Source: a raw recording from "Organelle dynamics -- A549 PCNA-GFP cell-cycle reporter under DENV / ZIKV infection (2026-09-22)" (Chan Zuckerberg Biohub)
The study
Live A549 human lung adenocarcinoma cells, endogenously tagged with PCNA-GFP, were left uninfected or infected with Dengue or Zika virus at MOI 5 (70,000 cells seeded per well) and imaged in 3D on the mantis label-free and light-sheet microscope. 28 fields were filmed per condition.

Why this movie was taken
It is one uninfected control field (well C2) for comparison with the infected wells; it was not chosen for any event. Left panel: PCNA fluorescence (white), a cell-cycle reporter that marks DNA replication foci in S phase. Right panel: label-free phase of the same field, one plane. 91 frames, 30 min apart, from 3 h to 48 h after the other wells were infected; 0.227 µm per pixel. No clock or scale bar is visible in the frames supplied. Fluorescence is a projection that may not span the cells' full depth, reduced in size, shown at fixed contrast with gamma 0.55; the brightest parts can saturate. Bleaching, drift and focus are uncorrected. No nuclear, membrane or infection marker is shown. Fields of one well may overlap, so they are not independent replicates.

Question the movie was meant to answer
How do PCNA signal, cell-cycle state and cell appearance behave over time without infection?

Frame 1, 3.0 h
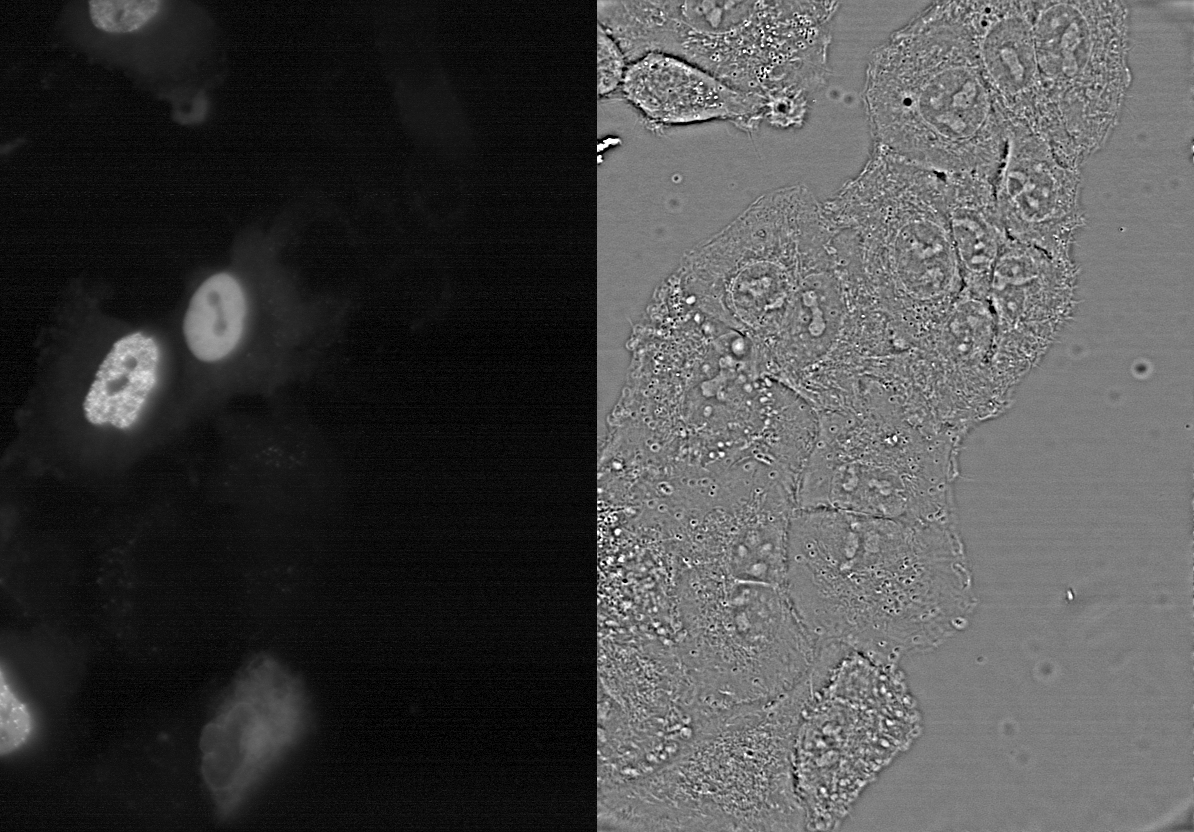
These are A549 lung adenocarcinoma cells, an epithelial line that grows as flat, adherent islands and divides roughly once a day in good culture. PCNA is the sliding clamp that holds DNA polymerases on their template. From other work, tagged PCNA is spread evenly through the nucleus in G1 and G2, gathers into replication foci in S phase, many and fine early, fewer and larger late, and disperses through the cell at mitosis. This uninfected field will show how those states follow one another without virus, the baseline for judging Dengue or Zika effects.

The cells now form a spread island with free edges, and the label-free image resolves their nucleoli and shared borders. Two neighbours are in different states: one nucleus is packed with PCNA foci and so is replicating DNA, while the other is smooth apart from its excluded nucleoli, so it is in G1 or G2, which a single frame cannot separate. Nuclei cut by the field's upper and left edges also look focal. A compact, granular cell at the lower margin carries a dim signal that fills its cytoplasm and outlines its nucleus but stays out of it, the reverse of working PCNA; autofluorescence or mislocalised tag is likelier. One untagged cell holds two abutting nuclei, a sign of an earlier failed division or a fusion. Most cells show almost no PCNA, probably because they lack the tag or express little, so their cycle state cannot be read.

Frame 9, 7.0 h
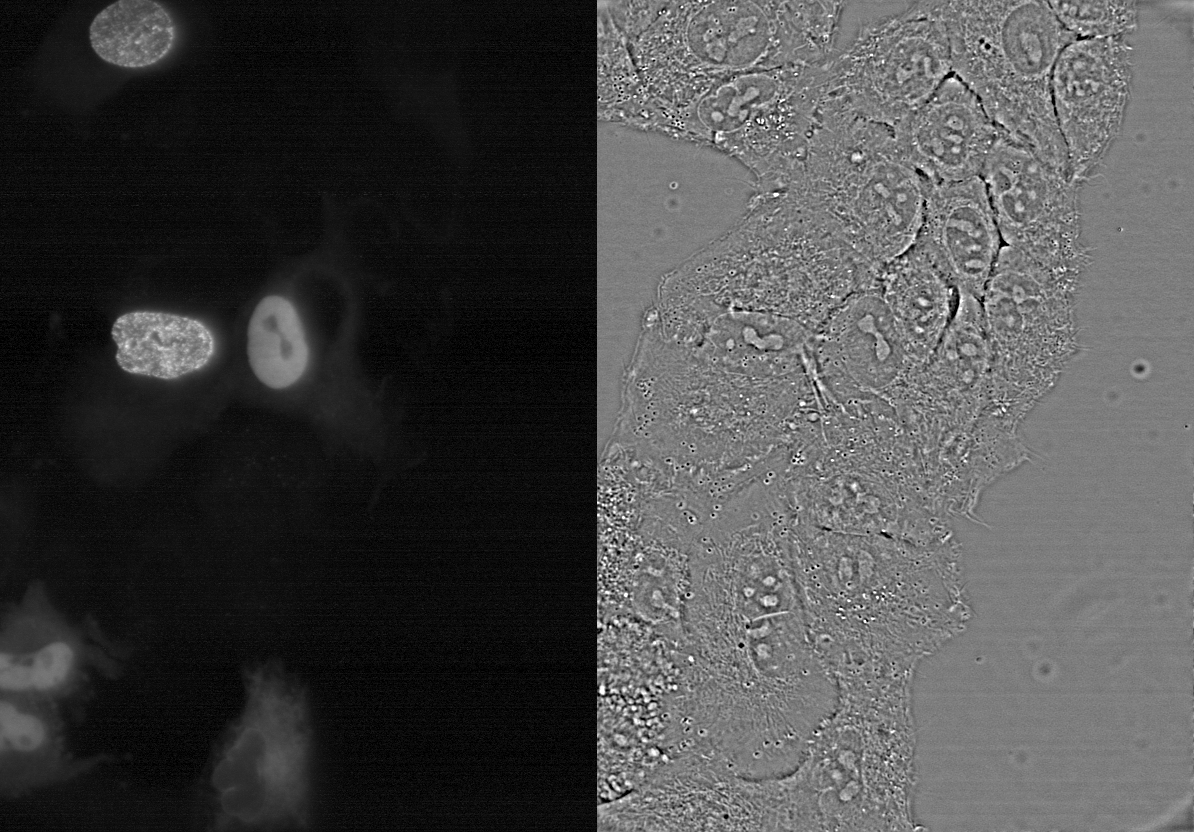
The island is actively proliferating, even where PCNA cannot be read. Three cells without visible PCNA round up in the upper part, one at 4.5 h, one at 5.0 h and one at 5.5 h; the last shows what looks like a metaphase plate. Each is replaced within about an hour by two flattening daughters. The tagged cell at the left edge also divides: its nucleus has lost its foci by 3.5 h, PCNA fills the rounded cell at 4.5 h, a furrow is visible at 5.0 h, and two daughter nuclei hold PCNA by 5.5 h. It was therefore in late S at 3 h and spent only about 1-1.5 h in G2, though the edge hides part of the cell.

The central S-phase nucleus keeps its foci, now finer and more evident at the rim, suggesting mid S phase, while its neighbour stays smooth, so G1 and G2 remain open. The upper group spreads to join the island.

The compact lower cell flattens out, so lasting stress looks unlikely, and its dim signal still avoids the nucleus.

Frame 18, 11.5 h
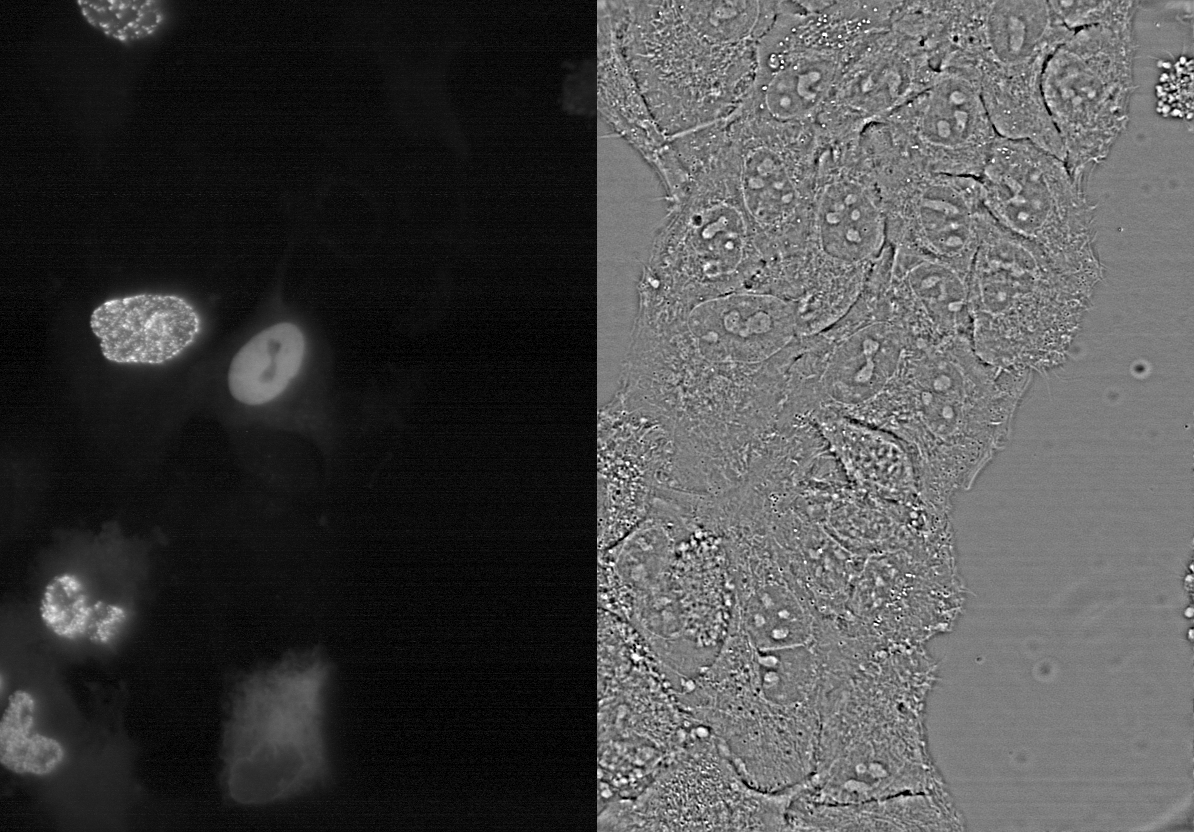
The two tagged daughters at the left edge have started replicating DNA. Their nuclei were smooth after division; foci appear in the lower one by 8.5 h and in the upper one at about 10.5 h, roughly 3.5 and 5.5 h after mitosis. PCNA is being loaded onto new forks, ending a G1 that looks short and differs between sisters. The first foci are bright and separate. Both nuclei are lobed, perhaps from faulty segregation or crowding by nearby vesicles, so repair or replication stress could contribute to the foci.

The central nucleus still carries dense foci, so its S phase has lasted at least 8.5 h. The uppermost nucleus now has fewer, more separate foci, suggesting late S. The smooth neighbour remains unchanged after 8.5 h, which favours G1 or a quiescent state over an ordinary G2.

Division continues among cells with little PCNA: a cell rounded at 7.5 h has given a respreading pair by 8 h, one rounded at 9.5 h has split by 10 h, and another rounded at 10.5 h has split by 11 h.

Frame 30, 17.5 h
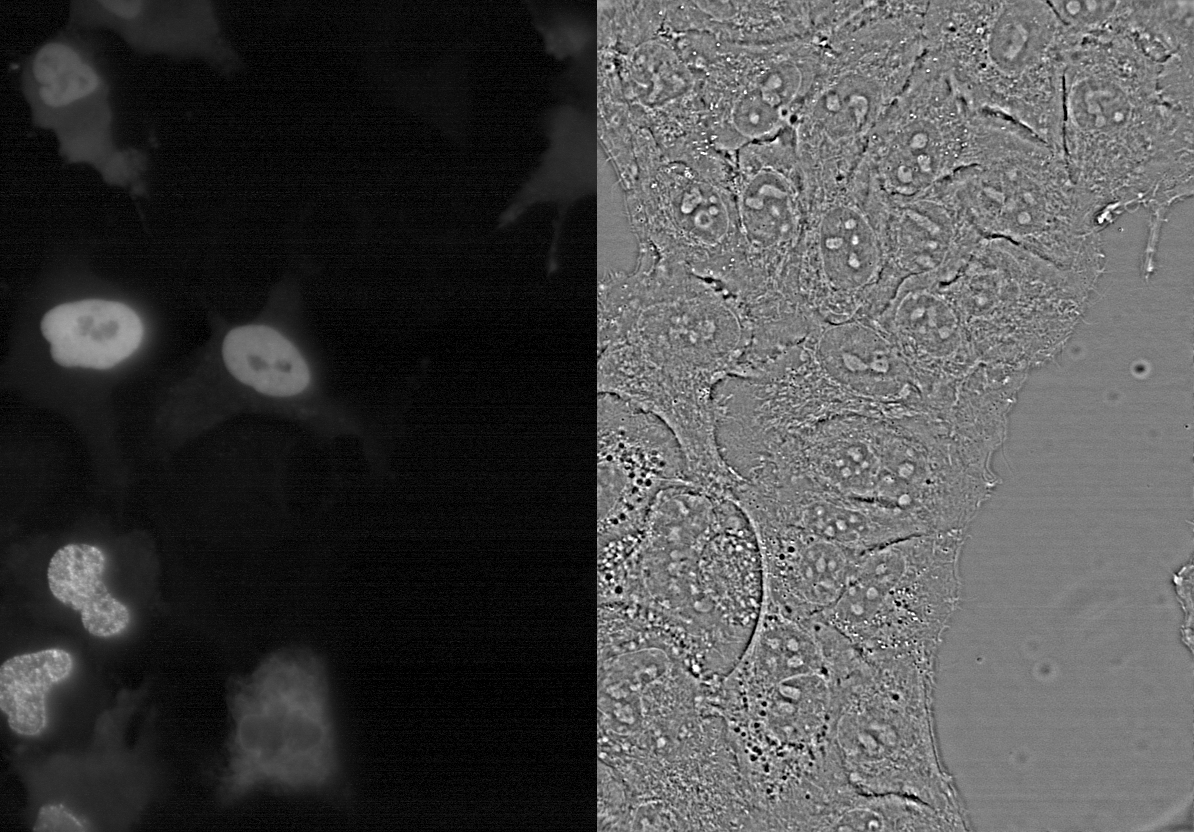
Two tagged cells finish replicating DNA, releasing PCNA from their forks. The central nucleus's foci grow coarser and more separate from 13 to 15 h, then vanish by 15.5 h, leaving smooth nucleoplasm around dark nucleoli. This orderly late-S sequence puts its S phase at 12 h or more, since it was already replicating at 3 h; it is now in G2. In HeLa cells S phase averaged only 7.2 h (PMC3447815), so replication here is slow. The uppermost cell confirms its late-S reading: its foci are gone by 12 h, PCNA fills the cell at 13.5 h as the nuclear envelope presumably breaks down, and two dimmer daughters are respreading by 14.5-15.5 h. Its G2 lasted about 1.5 h, whereas the central cell has not divided after 2 h.

The left-edge sisters still replicate, with finer foci and persistently lobed nuclei, so the lobing has not visibly stopped S phase. Another tagged nucleus, cut by the lower edge, also shows foci from about 13 h. The smooth neighbour has no foci for 14.5 h, and its PCNA signal has fallen by about a third. Falling PCNA accompanies cell-cycle exit in several lines (PMC5464964), but bleaching could do the same; G2 arrest remains possible.

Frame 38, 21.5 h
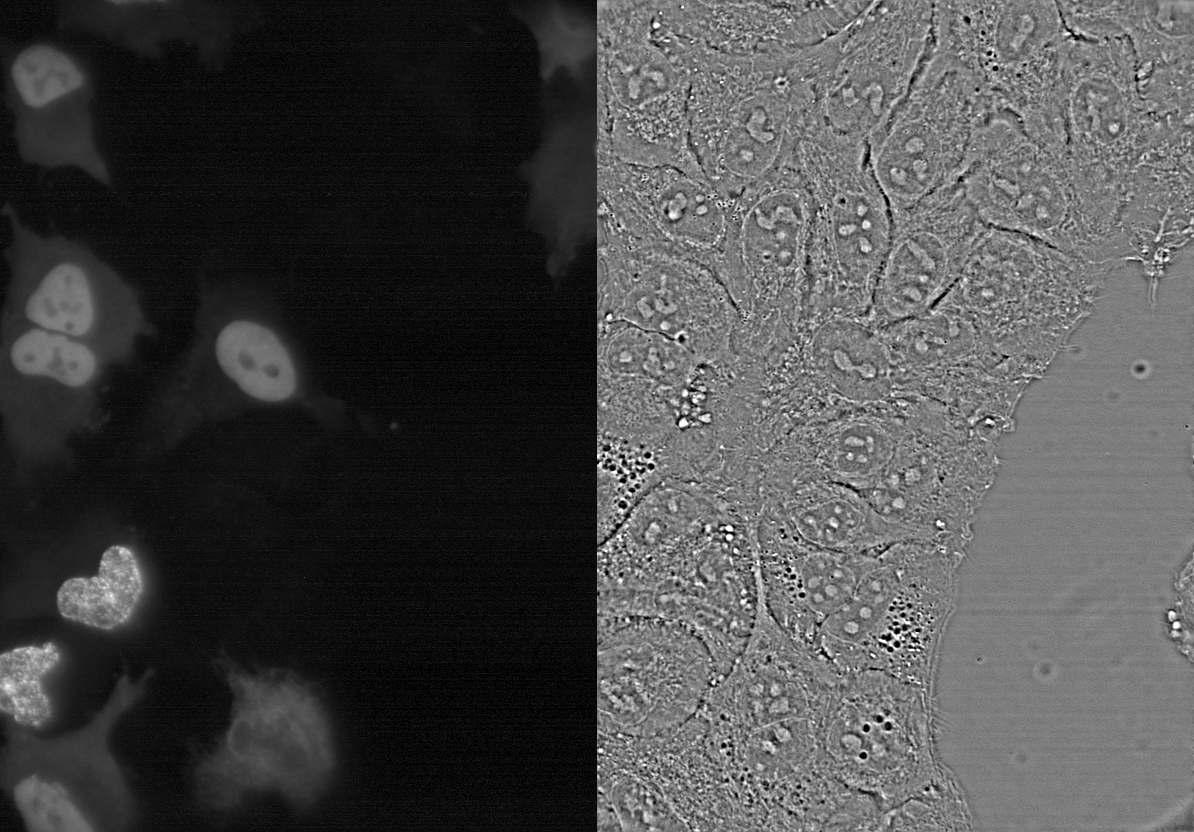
The central cell completes the cycle that began with its long S phase. Its nucleus is still intact at 17.5 h; by 18 h the cell has rounded on thin attachments and PCNA fills it, implying nuclear envelope breakdown. It has split by 18.5 h, and by 19 h two daughters are respreading with PCNA already back in their nuclei. Having lost its foci at 15.5 h, it spent roughly 2-2.5 h in G2. The daughters hold dimmer PCNA than their mother while the smooth neighbour barely dims over these hours, so partitioning between two cells, and probably continued cytoplasmic retention, explain this better than bleaching.

The left-edge sisters keep their foci more than 10 h into S phase. The upper sister's nucleus bends from a dumbbell into a heart shape, showing a deformable nucleus that keeps replicating. The lower-edge nucleus instead becomes smooth by about 18.5 h, ending its S phase. A small PCNA-containing body lies beside it, possibly a micronucleus from an earlier missegregation.

The uppermost cell's daughters are still smooth about 7.5 h after division, so their G1 already outlasts that of the left-edge sisters. The neighbour's 18.5 h without foci makes ordinary G2 still less likely.

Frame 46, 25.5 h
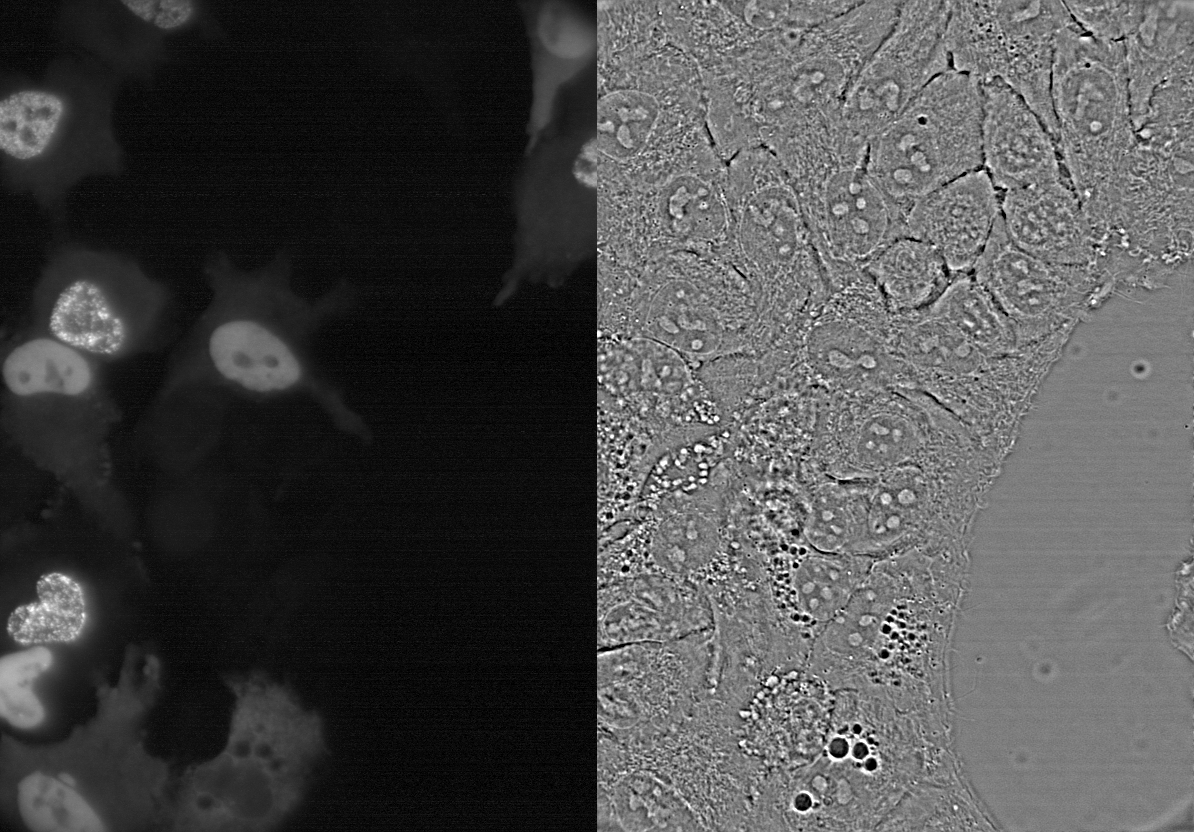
Replication is starting and finishing in different tagged cells. The uppermost cell's two daughters enter S phase together: bright foci appear in both at 22 h, ending a G1 of about 8 h. The central cell's daughters differ: one shows foci at 25 h, dense by 25.5 h, about 6.5 h after birth, while its sister stays smooth. A tagged nucleus at the right edge, smooth at 23 h, is focal by 24.5 h. The lower left-edge cell finishes instead: its foci coarsen into bright clusters at 23.5-24 h and are gone by 24.5 h, so its S phase took about 16 h, long but completed despite the lobed nucleus. Its sister still replicates. The smooth neighbour has gone 22.5 h without foci.

The untagged binucleate cell also divides. It retracts at 23.5 h and is a single round cell at 24 h; by 25 h three granular bodies occupy its place, two spreading and one still round. This is probably a tripolar division, a known outcome for binucleate bronchial epithelial cells (PMC5355243).

The dim lower cell develops large vacuoles that exclude its fluorescence. They look less dense than nucleoli, so fluid is likelier than lipid, and stress is possible.

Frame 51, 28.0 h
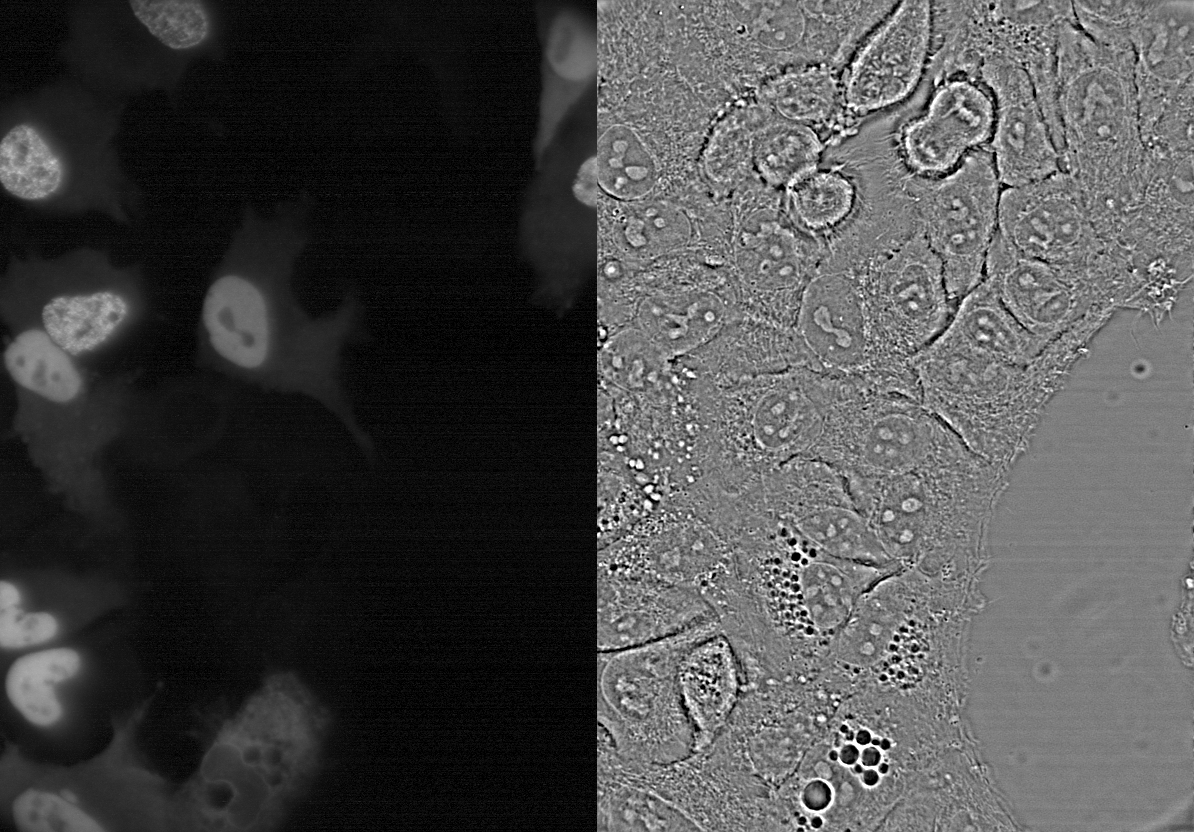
The left-edge sisters have now both completed S phase. The upper nucleus's foci gather into bright clusters at 26.5-27 h, and by 27.5 h PCNA is smooth. It replicated for about 17 h and finished 3 h after its sister, having started 2 h later. The two therefore progressed at similar rates, so most of the difference arose in G1. The lower sister has not divided after 3.5 h, already longer than the other G2 phases timed here.

One central daughter still replicates; its sister remains in G1 at about 9.5 h. The smooth neighbour reaches 25 h without foci.

Above, several cells with little PCNA retract and round at 27-28 h, opening a gap; one is furrowed around two chromatin masses, so it is in late anaphase or telophase.

All three products of the probable tripolar division persist. Two flatten and show nuclei; the third stays round, slides down through the island, then turns angular as it reattaches at 28 h. The dim cell's vacuoles multiply without virus, a caution because Zika can cause ER-derived vacuoles (PMC6971992).

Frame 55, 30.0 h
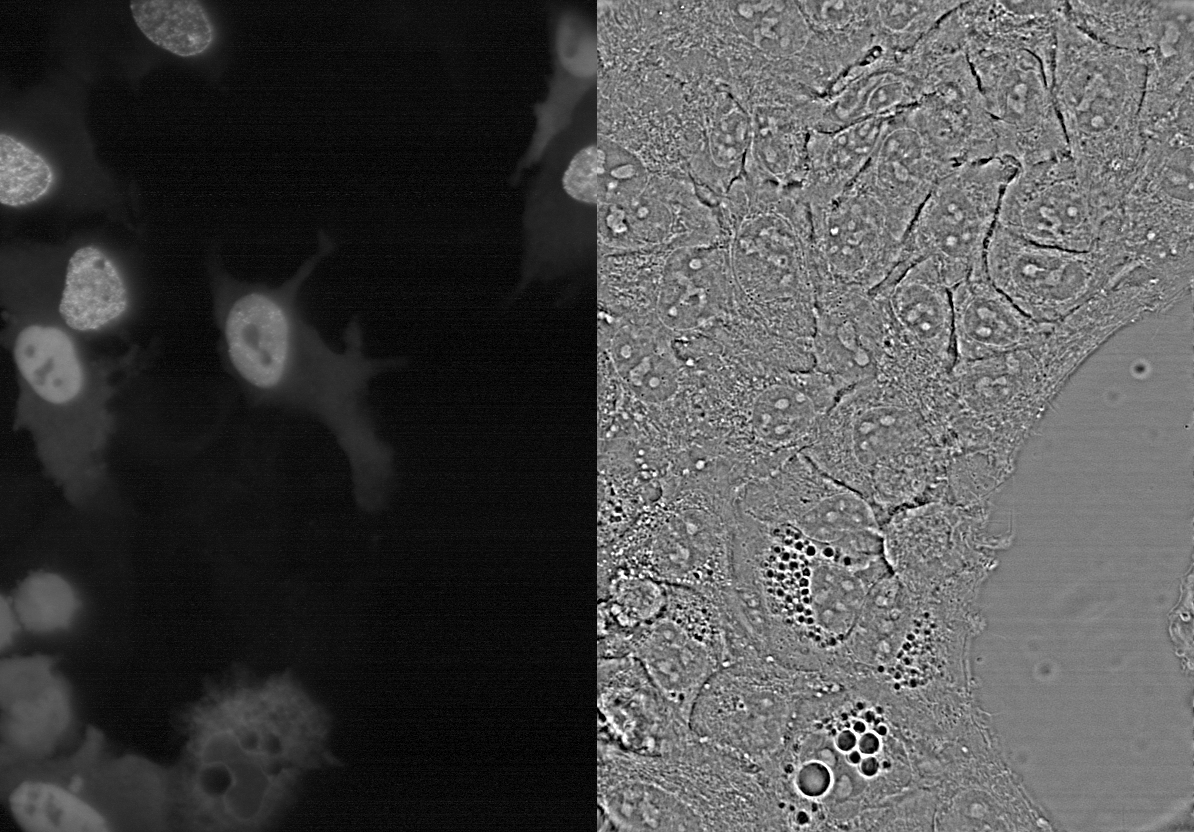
The left-edge sisters enter mitosis half an hour apart, so their S-phase lag narrows sharply in G2. PCNA fills the rounded lower sister by 29 h and the upper by 29.5 h, as expected once the envelope opens. By 30 h the upper has separated bodies, suggesting cytokinesis, and the lower is less round. G2 lasted 4-4.5 h in the lower sister but about 2 h in the upper; slower preparation or checkpoint delay are possible causes. Their full cycles took about 24-25 h, and the lobed nuclei did not block division.

The long-smooth neighbour starts replicating: scattered, partly peripheral foci appear only at 30 h. It has kept one intact nucleus and lacked foci since 3 h, so it waited at least 27 h before entering S phase. G2 arrest would have required replication again without mitosis, so prolonged G1 or reversible quiescence is now the better reading. The other smooth nucleus, the waiting central daughter, is unchanged 11.5 h after birth.

Above, the furrowed cell yields two flattening daughters by 28.5-29 h, and respreading neighbours close the gap.

